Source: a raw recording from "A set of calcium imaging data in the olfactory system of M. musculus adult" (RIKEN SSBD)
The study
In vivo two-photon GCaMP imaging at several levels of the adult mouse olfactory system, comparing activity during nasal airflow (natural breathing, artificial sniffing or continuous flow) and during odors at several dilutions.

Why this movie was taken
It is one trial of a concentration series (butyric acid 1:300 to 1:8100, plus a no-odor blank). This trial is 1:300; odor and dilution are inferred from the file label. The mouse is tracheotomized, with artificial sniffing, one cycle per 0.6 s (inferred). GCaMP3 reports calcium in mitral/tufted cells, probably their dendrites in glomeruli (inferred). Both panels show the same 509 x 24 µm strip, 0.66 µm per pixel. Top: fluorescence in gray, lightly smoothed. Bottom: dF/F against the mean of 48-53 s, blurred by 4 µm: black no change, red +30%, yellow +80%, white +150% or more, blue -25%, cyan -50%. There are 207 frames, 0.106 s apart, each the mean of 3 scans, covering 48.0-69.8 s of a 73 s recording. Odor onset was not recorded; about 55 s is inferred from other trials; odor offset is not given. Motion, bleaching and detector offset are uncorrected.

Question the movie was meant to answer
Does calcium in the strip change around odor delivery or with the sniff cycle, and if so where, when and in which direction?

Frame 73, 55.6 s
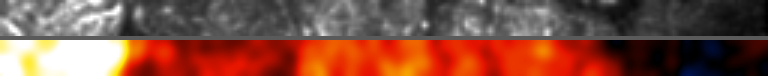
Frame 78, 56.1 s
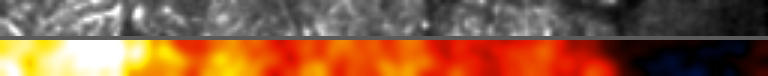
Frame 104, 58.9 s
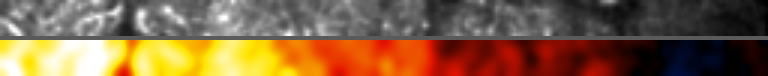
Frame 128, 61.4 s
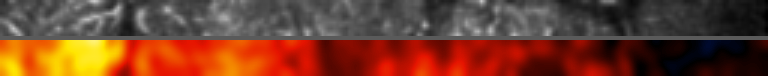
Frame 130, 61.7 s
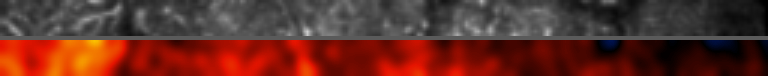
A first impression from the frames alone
The bright glomerulus responds least to the strongest odor and fades while its neighbours hold. Here it peaks near 50% at 55.4 s and fades to about 10-20%, while by the notes it reaches 85% at 1:900 and 130-140% at the two weakest doses. At 55.6 s it loses calcium just as the territories beside it gain. A monotonic dose response is the usual expectation for receptor activation, so something reduces output at high dose. Inference: inhibition from newly recruited glomeruli, depolarization block of its sensory neurons, or adaptation left over from previous trials.

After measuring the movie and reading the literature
One glomerulus responds less to stronger butyric acid
In one mouse, with one trial per dose, a smell-sensitive cluster in the olfactory bulb gave its largest calcium response to the weakest butyric acid and its smallest to the strongest, but it is untested whether dose itself or earlier exposure to the odor is the cause.

Two limits come first. There is one trial per dose in one mouse, and the trial order is not recorded, so the cause is untested; a test of time direction from image drift was inconclusive.

The bright glomerulus (B) responds in inverse order of dose in 4 of 4 odor trials: 50% at 1:300, 84% at 1:900, 134% at 1:2700, 147% at 1:8100, with no onset response in the one blank. The last two differ little. The order survives conversion to absolute fluorescence and errors of half the recovered black level. In the same frames one territory (A) is flat, a second (C) responds only to the two strongest doses, and a third (D) grows with dose. Rundown, laser level or mislabelled doses cannot easily give that mixture; neither can averaging 3 scans per frame.

Two parts of the first account need changing. The fade is not a high-dose effect: B falls to 0.26-0.39 of its peak cycle at all four doses. And the loss at 55.6 s belongs to the sniff rhythm, as B runs nearly opposite to D during odor at every dose.

Timing narrows the causes. By 0.1-0.2 s after A responds, B is at 18-22% at 1:300 against 94-116% at 1:8100. C starts about half a second later, so it cannot cause the first-sniff deficit. Slow adaptation within the trial fails for the same reason, and depolarization block fits poorly with B's slow climb.

Fast inhibition from D or unseen glomeruli, weaker nasal input, and carry-over remain. For carry-over, B's resting rhythm is roughly opposite to D in the blank and 1:8100, but nearly in step in the three stronger trials, as it is after odor at the two weakest doses. Dose-adjacent trials also look most alike, as if recorded in dose order. Against it: late images approached the next dose's baseline for only one of three odor steps, the blank's place in the sequence was not upheld, file numbers run from strong to weak, the after-odor rhythm at 1:300 does not come into step, A lost nothing, and published habituation is milder. I give carry-over 40%, fast inhibition 35%, reduced input 18%, imaging or chance 7%.

The kind of effect is known. PMC11908152, opened, reports that 39% of categorised mitral/tufted glomeruli rise then fall with concentration, especially sensitive ones. What is left is one more example, sniff-resolved, and an unexplained resting phase change. The likely source paper (Iwata and colleagues 2017) could not be read. A shuffled, repeated series with long gaps would decide.

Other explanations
1. Fast inhibition growing with dose, about 35%, untested. FOR: deficit within 0.1-0.2 s; B's half-rise moves later with dose (0.04, 0.12, 0.17, 0.25 s after A); D rises faster at high dose; PMC11908152 finds such curves common and links them to sensitivity. AGAINST: the visible C territory responds too late and its recruitment does not deepen B's proportional fade; A, immediate, is equally strong at all doses. The source would have to be D or glomeruli outside the strip.

2. Reduced sensory input at high dose (depolarization block, receptor-level inhibition), about 18%, untested. FOR: would give a uniformly low B; PMC8059884 finds M/T suppression nearly always matched by less glutamate. AGAINST: block should allow a steep initial transient; B climbs slowly (18, 22, 30, 48%).

3. Imaging or chance, about 7%. Field and focus drift are real and follow dose order, and one trial per dose allows ordinary variability. AGAINST: A flat, C and D opposite, texture in B similar (r 0.90-0.97), order robust to black level.

4. Slow adaptation within the trial as cause of the dose effect: against it, the deficit is present in the first sniff and the proportional fade is alike at all 4 doses.

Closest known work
Nearest, opened: PMC11908152. Two-photon GCaMP6f in M/T glomeruli of awake mice, five concentrations; 39% of 915 categorised glomeruli rise then fall, more so in sensitive ones; its model gives the most sensitive a decreasing curve; authors invoke inhibition. Same: a sensitive glomerulus, still excited but less at higher dose, beside others that grow. Differs: odor, awake state, many glomeruli and repeats there. Left as new here: only an example in which the decline covers the whole tested range, seen sniff by sniff, with a resting phase change of unknown cause.

PMC4585128 (opened): 30 s odor lowers later responses for about 4 min, attributed to the periphery. Differs: one dose, wide-field, smaller loss.

PMC8059884 (opened): M/T suppression mirrored in glutamate input. Differs: no dose series of this kind in the passages read.

PMC12236928 (opened): early glomeruli suppress mitral/tufted cells of later ones. Differs: measured mainly in daughter cells.

PMC5517565 (passages opened): output falls 51% for an 11 to 0.12% dilution; PMC11908152 says it found only monotonic curves.

PMC6666444 (Lecoq 2009; could not be opened): by title a likely relative, not read.

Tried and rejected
- Elevated baseline, display scaling or black-level error as the whole cause: rejected.
- Visible C territory as the inhibitor of the first sniff: rejected by timing; equal proportional fade with and without C.
- 'Loses calcium as neighbours gain' as a single event: rejected, it recurs with each sniff.
- Arrow of time from image drift: run, inconclusive.
- Blank as first trial: suggested by the full image, not upheld after contrast normalisation; withdrawn.
- Blank brightness against odor trials: not used, contrast scale is per movie.
- Projection, averaging or excerpting: each frame averages 3 scans and the movie omits 0-48 s and the last 3 s. The averaging blurs under 0.1 s and cannot make a threefold difference lasting seconds. The omitted opening could hide when sniffing or earlier activity began. The 24 µm strip cannot show neighbours outside it. There is no z-projection known, and the strip may mix overlying processes.
- Opening Mouse2_2: not available.

